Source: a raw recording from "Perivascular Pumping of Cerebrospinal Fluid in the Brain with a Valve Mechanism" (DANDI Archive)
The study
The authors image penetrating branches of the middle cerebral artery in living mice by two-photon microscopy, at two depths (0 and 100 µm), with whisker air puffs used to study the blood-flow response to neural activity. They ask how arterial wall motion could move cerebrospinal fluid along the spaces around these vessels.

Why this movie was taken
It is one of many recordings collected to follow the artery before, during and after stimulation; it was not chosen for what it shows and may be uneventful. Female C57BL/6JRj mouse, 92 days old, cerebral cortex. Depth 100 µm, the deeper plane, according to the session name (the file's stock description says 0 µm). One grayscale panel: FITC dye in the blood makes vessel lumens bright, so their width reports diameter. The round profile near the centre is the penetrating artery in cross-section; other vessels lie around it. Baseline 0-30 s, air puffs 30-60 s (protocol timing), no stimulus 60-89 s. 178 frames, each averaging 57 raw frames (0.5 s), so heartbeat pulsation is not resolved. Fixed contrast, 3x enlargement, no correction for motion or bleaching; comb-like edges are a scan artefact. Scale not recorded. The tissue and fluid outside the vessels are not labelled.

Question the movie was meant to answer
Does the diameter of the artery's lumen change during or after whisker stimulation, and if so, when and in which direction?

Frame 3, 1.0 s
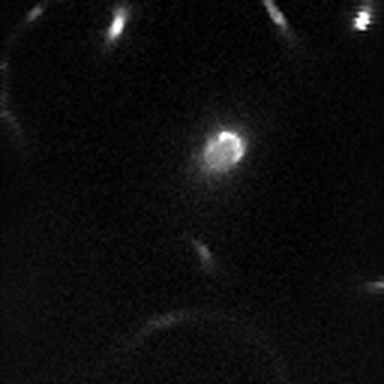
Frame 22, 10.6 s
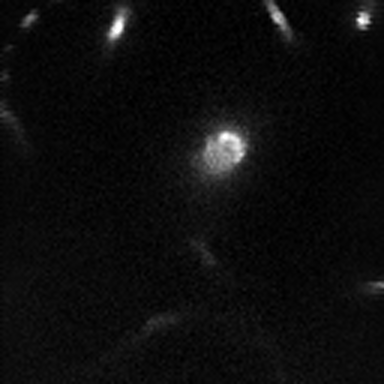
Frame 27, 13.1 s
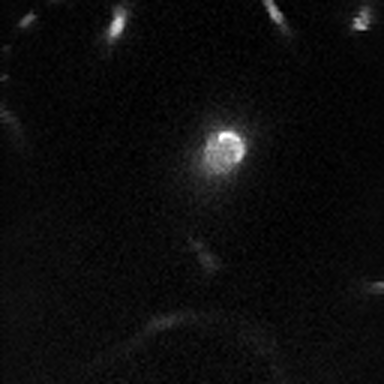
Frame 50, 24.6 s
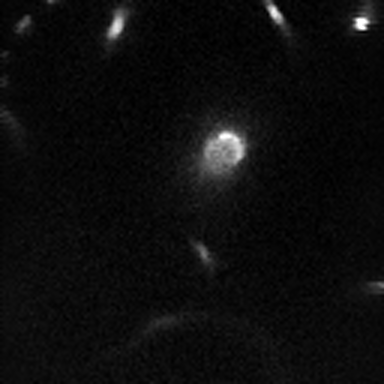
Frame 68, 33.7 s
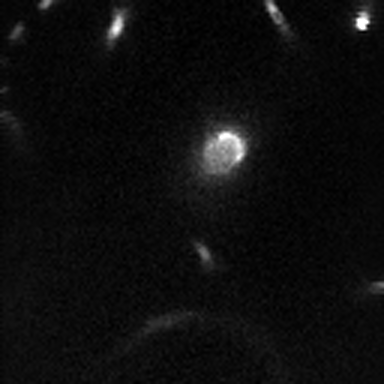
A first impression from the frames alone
Minute-long near-stall with creep at fixed pocket spacing, then release. Seen: short plasma pockets separated by dark stretches creep the same way from about 1 s, keep their length and spacing, jump at 35.7-36.7 s, then hardly move until flow breaks free at 58.9 s. The artery keeps its width to within a few percent and nearby segments go on flickering. Known: FITC marks plasma and red cells exclude it; most cortical stalls reported in other work last under 8 s (PMC10495839). Inference: a packed red-cell column is leaking slowly past an obstruction or is driven by almost no pressure difference. Creep followed by a lurch suggests a plug that yields in steps, such as a deforming white cell, though no plug is visible. The release falls near the end of the puffs, but in another recording this capillary restarted before them, so no link is shown.

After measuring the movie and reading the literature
A brain capillary jams, creeps, lurches and restarts
In one capillary of a living mouse brain the blood almost stopped for about 58 seconds, its train of red cells creeping along as one column, lurching once and then restarting in a stop-and-go way; near-stops were seen in 4 episodes in this one mouse, the lurch in only 1 of them, and the cause was not seen.

First, what could not be tested: cells are unlabelled, one plane was imaged, raw frames were not available and the source paper could not be read. The cause of the jam is therefore inferred.

What is seen. FITC marks plasma; red cells are dark. In one capillary a sharp pattern of bright pockets and dark stretches persists from 1.0 s to about 58 s. It creeps at about 0.5-0.8 px/s, speeds up to about 1.5 px/s from 26 s, lurches about 20 px at 36.2-36.7 s, then creeps at 0.25 px/s until release at 58.9-59.4 s. A dark stretch between two pockets stays 25-28 px long through the lurch, so the same column moved rigidly. Neighbouring vessels do not step, and the artery is 44.36 px wide before and after release.

Corrections to the first reader. At 9-10 s the column moved 3-4 px forward and back. Spacing towards the field edge shrank from about 55 to 51 px. Release was not clean: still patterns return until the end of the movie.

Could processing produce it? Each frame averages 57 raw frames. Fast cells would blur to grey, as in rec_16006626 after its release; sharp drifting pockets cannot arise that way. Averaging does hide motion within 0.5 s, so the true lurch speed is unknown. The field edge and 3x enlargement can distort distances there; the excerpt omits only the last 54 raw frames.

How often? Four near-still episodes in three recordings of one mouse; the lurch in 1 of 4. In two other mice 0 of 4 tested capillaries had a persistent run, a weak control. Releases at about 20, 26, 59 and 64 s do not establish a puff link; two precede the puffs, two lie near their end.

Why? A yielding cell-scale obstruction is the leading inference (about 45%), near-zero pressure difference the main rival (about 35%). In rec_16006625 a dark stretch enters one branch mouth as its neighbour restarts, which looked like a plug changing branch. A further test speaks against a simple plug: it grows from 11 to 21 px, and that branch was not shown to flow before. I no longer rely on it.

Known or new? Stalls of seconds to minutes, recurrence and reversals are known (PMC13334891, PMC12340613), and residual drift is anticipated by the nearest paper, PMC10495839. What is left is a measured creep-lurch-restart trace of one stall: a clear new case of a known kind.

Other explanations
1. Almost no pressure difference between the two ends (bridging capillary, or flow diverted at a junction), about 35%. For: reversible excursion; in rec_16006626 the top-right pocket drifts opposite to the slant of the later flow; stop-and-go afterwards. Against: abrupt 20 px lurch and abrupt restarts. Can coexist with a plug; no pressure or upstream data.
2. Pericyte narrowing or outside compression, about 10%: not visible, but the obstruction may be out of field; untested.
3. Brain motion, focus or scan artefact, <2% for the stall; in-plane shifts are <1.5 px without steps at lurch or release. Axial motion not measured.
4. Fast traffic hidden by averaging, <2%: see full report.
5. Puffs trigger the release, about 8%: four releases at about 20, 26, 59 and 64 s; two precede the puffs, but two fall within about 5 s of their end. Four events cannot settle it.

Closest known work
Nearest: PMC10495839 (opened in part), Bessel two-photon stall survey. Same: the same red cells persisting between frames mark a stall, with a correlation test; most stalls <8 s; it remarks that small shifts of red cells between frames would mean speeds of the order of µm/s rather than mm/s. Left as different: in the passages read, no creep-lurch-restart trace.
PMC13334891 (opened in part), review: OCT stalls average about 15 s and last up to a minute, more with acute windows and isoflurane; vessels re-stall; Kleinfeld 1998 saw stalling and occasional reversal; neutrophil plugs. Same duration, recurrence, reversal; no creep kinetics in the passages read.
PMC12340613 (opened in part): stalls can last minutes and recur in the same capillaries; measures oxygen, not column motion.
PMC8962364 (opened in part): leukocyte adhesion and stalling after pericyte loss.
PMC13351919 (opened in part): transient lingering of red cells at bifurcations.
PMC8754422 (opened): none of my search words matched.

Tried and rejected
In-plane motion as cause of the lurch or the f19-20 excursion. Averaging alias. Lower bright segment as continuation of the stalled vessel: dark stretches never enter it. Dilation as trigger of release: artery 44.36 px before and after f118; in the siblings 44.65 to 44.84, 44.39 to 44.88 and 45.78 to 45.38 px around releases, within about 1 SD (0.4-0.6 px) or slightly above it, and of mixed sign. Moving plug in rec_16006625: weakened by its growth from 11 to 21 px and by the uncertain earlier flow of that branch. Automatic shifts >20 px after release ignored as mismatches. The main top-right capillary brightened from about 96 to 132 grey levels from f41-80 to f90-117, before the release; unexplained and not used. rec_16006614 was not opened. 'Hour-scale' spacing of recordings, in the first draft, had no basis and is removed.

